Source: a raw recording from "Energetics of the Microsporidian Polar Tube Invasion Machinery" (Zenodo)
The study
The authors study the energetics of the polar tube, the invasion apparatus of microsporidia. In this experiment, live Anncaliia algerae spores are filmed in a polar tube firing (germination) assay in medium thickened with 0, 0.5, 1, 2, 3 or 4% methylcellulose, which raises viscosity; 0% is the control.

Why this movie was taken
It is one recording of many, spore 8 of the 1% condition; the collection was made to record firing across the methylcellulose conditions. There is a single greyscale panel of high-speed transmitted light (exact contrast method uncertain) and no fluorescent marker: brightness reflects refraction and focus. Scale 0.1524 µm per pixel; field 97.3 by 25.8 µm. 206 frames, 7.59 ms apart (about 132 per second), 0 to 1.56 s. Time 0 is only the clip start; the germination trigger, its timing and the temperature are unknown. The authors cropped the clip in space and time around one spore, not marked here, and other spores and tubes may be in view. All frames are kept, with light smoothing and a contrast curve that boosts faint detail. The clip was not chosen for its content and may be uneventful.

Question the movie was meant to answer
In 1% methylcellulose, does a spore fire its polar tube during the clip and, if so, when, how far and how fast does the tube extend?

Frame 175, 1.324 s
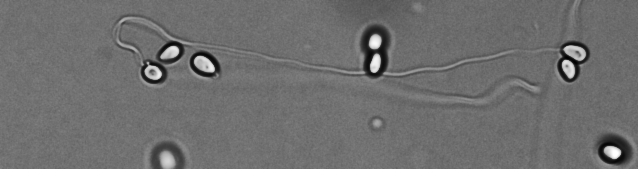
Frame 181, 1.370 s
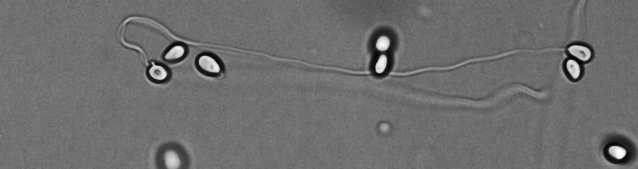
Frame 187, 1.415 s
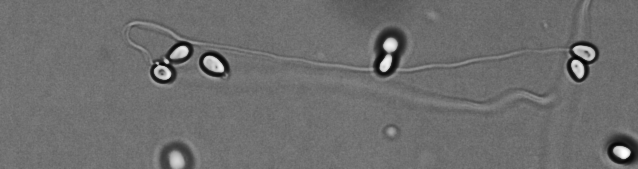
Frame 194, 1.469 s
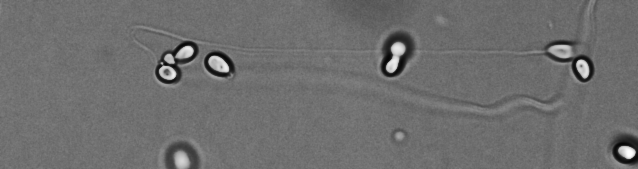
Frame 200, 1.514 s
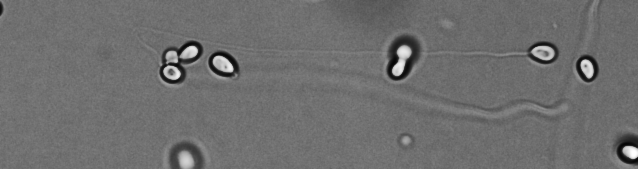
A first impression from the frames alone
Tube loses contrast along its whole length in well under 0.1 s as the drop swells, as if cargo stored in the tube is squeezed out. The tube keeps strong contrast through its roughly 0.7 s pause. Most of it is still clear at 1.423 s, and nearly all of it is thin and faint by 1.469 s while the drop enlarges. A 2.5 µm sphere is at most about 8 µm³, and a 75 µm tube would hold that with a lumen of about 0.37 µm. So much of the delivered material could have been spread along the tube during the pause and expelled as the wall contracts. That would make wall recoil part of the delivery engine, instead of only a consequence of delivery. Defocus during straightening also dims the tube.

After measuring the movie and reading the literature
Invasion tube fades as it delivers its cargo
In all five filmed spores whose contents appeared as a drop at the tip of the invasion tube, the tube lost much of its contrast as the drop grew, which fits a cargo-filled tube emptying; whether the tube wall helps push the cargo out was not tested.

What was not tested comes first: nothing here measures the force on the cargo, the true width of the tube or the depth of its focus. The cause of the fading is inferred and the role of wall recoil is open.

A microsporidian spore infects by firing a hollow tube and passing its living contents through it. In this movie a drop appears at the tip at frame 185 and the tube then fades. Contrast fell to 0.36-0.50 in five mid-tube windows and 0.24 in the tip loop, with half-loss moving from frame 188 near the spore to 193.7 near the tip, about 43 ms. A second, dimmer tube in the same frames showed no step.

Fading accompanied drop growth in 5 of 5 movies with a drop, this one included: four measured, one judged by eye. One movie without a visible drop did not fade. The spore-to-tip order was clear in 2 of 4, weak in 1 and absent in 1, so a travelling front is not general.

The best check on focus is 0% spore 12, whose distal tube moved at most a pixel and still lost 60-71% of displayed contrast without broadening. Against this, apparent width rose in 1% spore 5 and a control tube there fell to 0.74 some ten frames later; the tube near the spore in 0% spore 12 did not fall cleanly. Defocus may contribute.

I infer that cargo leaves a filled tube, probably with narrowing. Related species have filled tubes of 120-205 nm and empty ones of 80-110 nm, and a wall thought to stretch and contract. Dilution would look the same here.

The first reader's larger claim, that much of the drop was stored in the tube and squeezed out, is unlikely but not excluded. Published diameters give 0.9-2.5 µm³ per 75 µm of tube against rough drop volumes of 9-17 µm³, though reviews quote enlargement to 600 nm. Timing is mixed: the drop led fading in 1% spore 5, while fading kept pace with or led the drop in 0% spore 12. Spore buckling, the authors' engine, fits a change in the 2% spore but not the main spore's flat centre. Main-tube shortening, about 77 to 67 µm, mostly followed fading.

Nearest in print is PMC10931468, static filled and empty tubes in another species. What remains new is the live timing in A. algerae, unless Frixione 1992, unread, has it. A cargo dye with focal stacks would settle emptying; volume calibration would bear on recoil.

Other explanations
Causes of fading:
1. Defocus as main cause, about 10%. For: main mid-tube moves 9-17 px; widths rise in 1% spore 5; its control tube also falls later. Against: near-stationary distal tube in 0% spore 12; second tube in main has no step. Depth not measured.
2. Dilution by watery fluid without narrowing, about 15%. Cannot be separated here from narrowing; published empty tubes are narrower, in other species.
3. Illumination or display change, <2%. Frame means, noise and a neighbouring spore are stable.

Drivers of delivery (separate question, untested):
A. Spore-side push (buckling or similar) with passive narrowing, favoured at about 65%. For: 2% spore 5 bright interior shrinks 564 to 312 px in frames 166-176; source-paper model; drop precedes fading in 1% spore 5. Against: main spore centre is flat at frames 100-188 while the drop begins and proximal tube fades, rising only at 190-193; 1% spore 5 shows no obvious change by eye. So a concurrent spore change was measured in 1 of 2 spores.
B. Wall recoil expelling most of the drop, about 10%. For: fading leads drop volume in 0% spore 12. Against: volume estimate; main shortening mostly follows fading.
C. Mixture or other, about 25%.

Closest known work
Nearest: PMC10931468 (opened in passages, V. necatrix): cryo-ET of cargo-filled tubes (>120 nm, thin wall) and empty tubes (<120 nm, thick wall); the authors propose that the wall stretches for cargo and contracts after ejection, and mention mechanical recoil. Same: filled-to-empty narrowing. Differs: static snapshots, other species. What is left as new: the live timing of fading against drop growth in A. algerae.
PMC10865828 (opened, N. bombycis): tubes without vesicles 80-110 nm, with vesicles 120-205 nm; called elastic. Static.
PMC7526891 (opened, A. algerae and others): live three phases; after ejection E. hellem tube shortens 24%, A. algerae 3%; nuclei pause in the tube. Passages read do not report fading.
PMC10468886 (opened, review): tube can enlarge to 600 nm; shortens once sporoplasm is released.
PMC10381864 (opened, review): diameter rises from 100 to 600 nm in sporoplasm transport.
PMC10942582 (opened): source paper, buckling model.
PMC12585474 (opened): abstract only, nothing on this.
Frixione et al. 1992, cited for discharge dynamics, could not be read and may describe the fading.

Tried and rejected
Windows touched by spores (main nearest-spore and x=165; 0% x=620) and the untracked tip-loop window were not used for the loss ratio. The 0% x=575 window (ratio 0.77) is less clearly contaminated and counts as a weak case, not a failure to ignore.
FWHM in 1% spore 5 window b (2.16 µm) and profile-integral ratios in 1% spore 5 (one at -12.7) and 2% spore 5 (0.12-0.68) were unstable.
Tube width (0.1-0.2 µm) is below resolution, so no width is claimed. The squeezed main drop was given no volume.
Could processing make the effect? No projection or time averaging is stated; all frames are kept. A fixed asinh curve and light smoothing change the ratios but cannot create a timed, tube-only fall. A single focal plane does leave defocus open. Clips are author-cropped around firing spores, so 5 of 5 is not an unbiased rate.
Not run: focal stacks, cargo label, per-movie front-speed statistics, contrast measurement of the 0.5% movie.

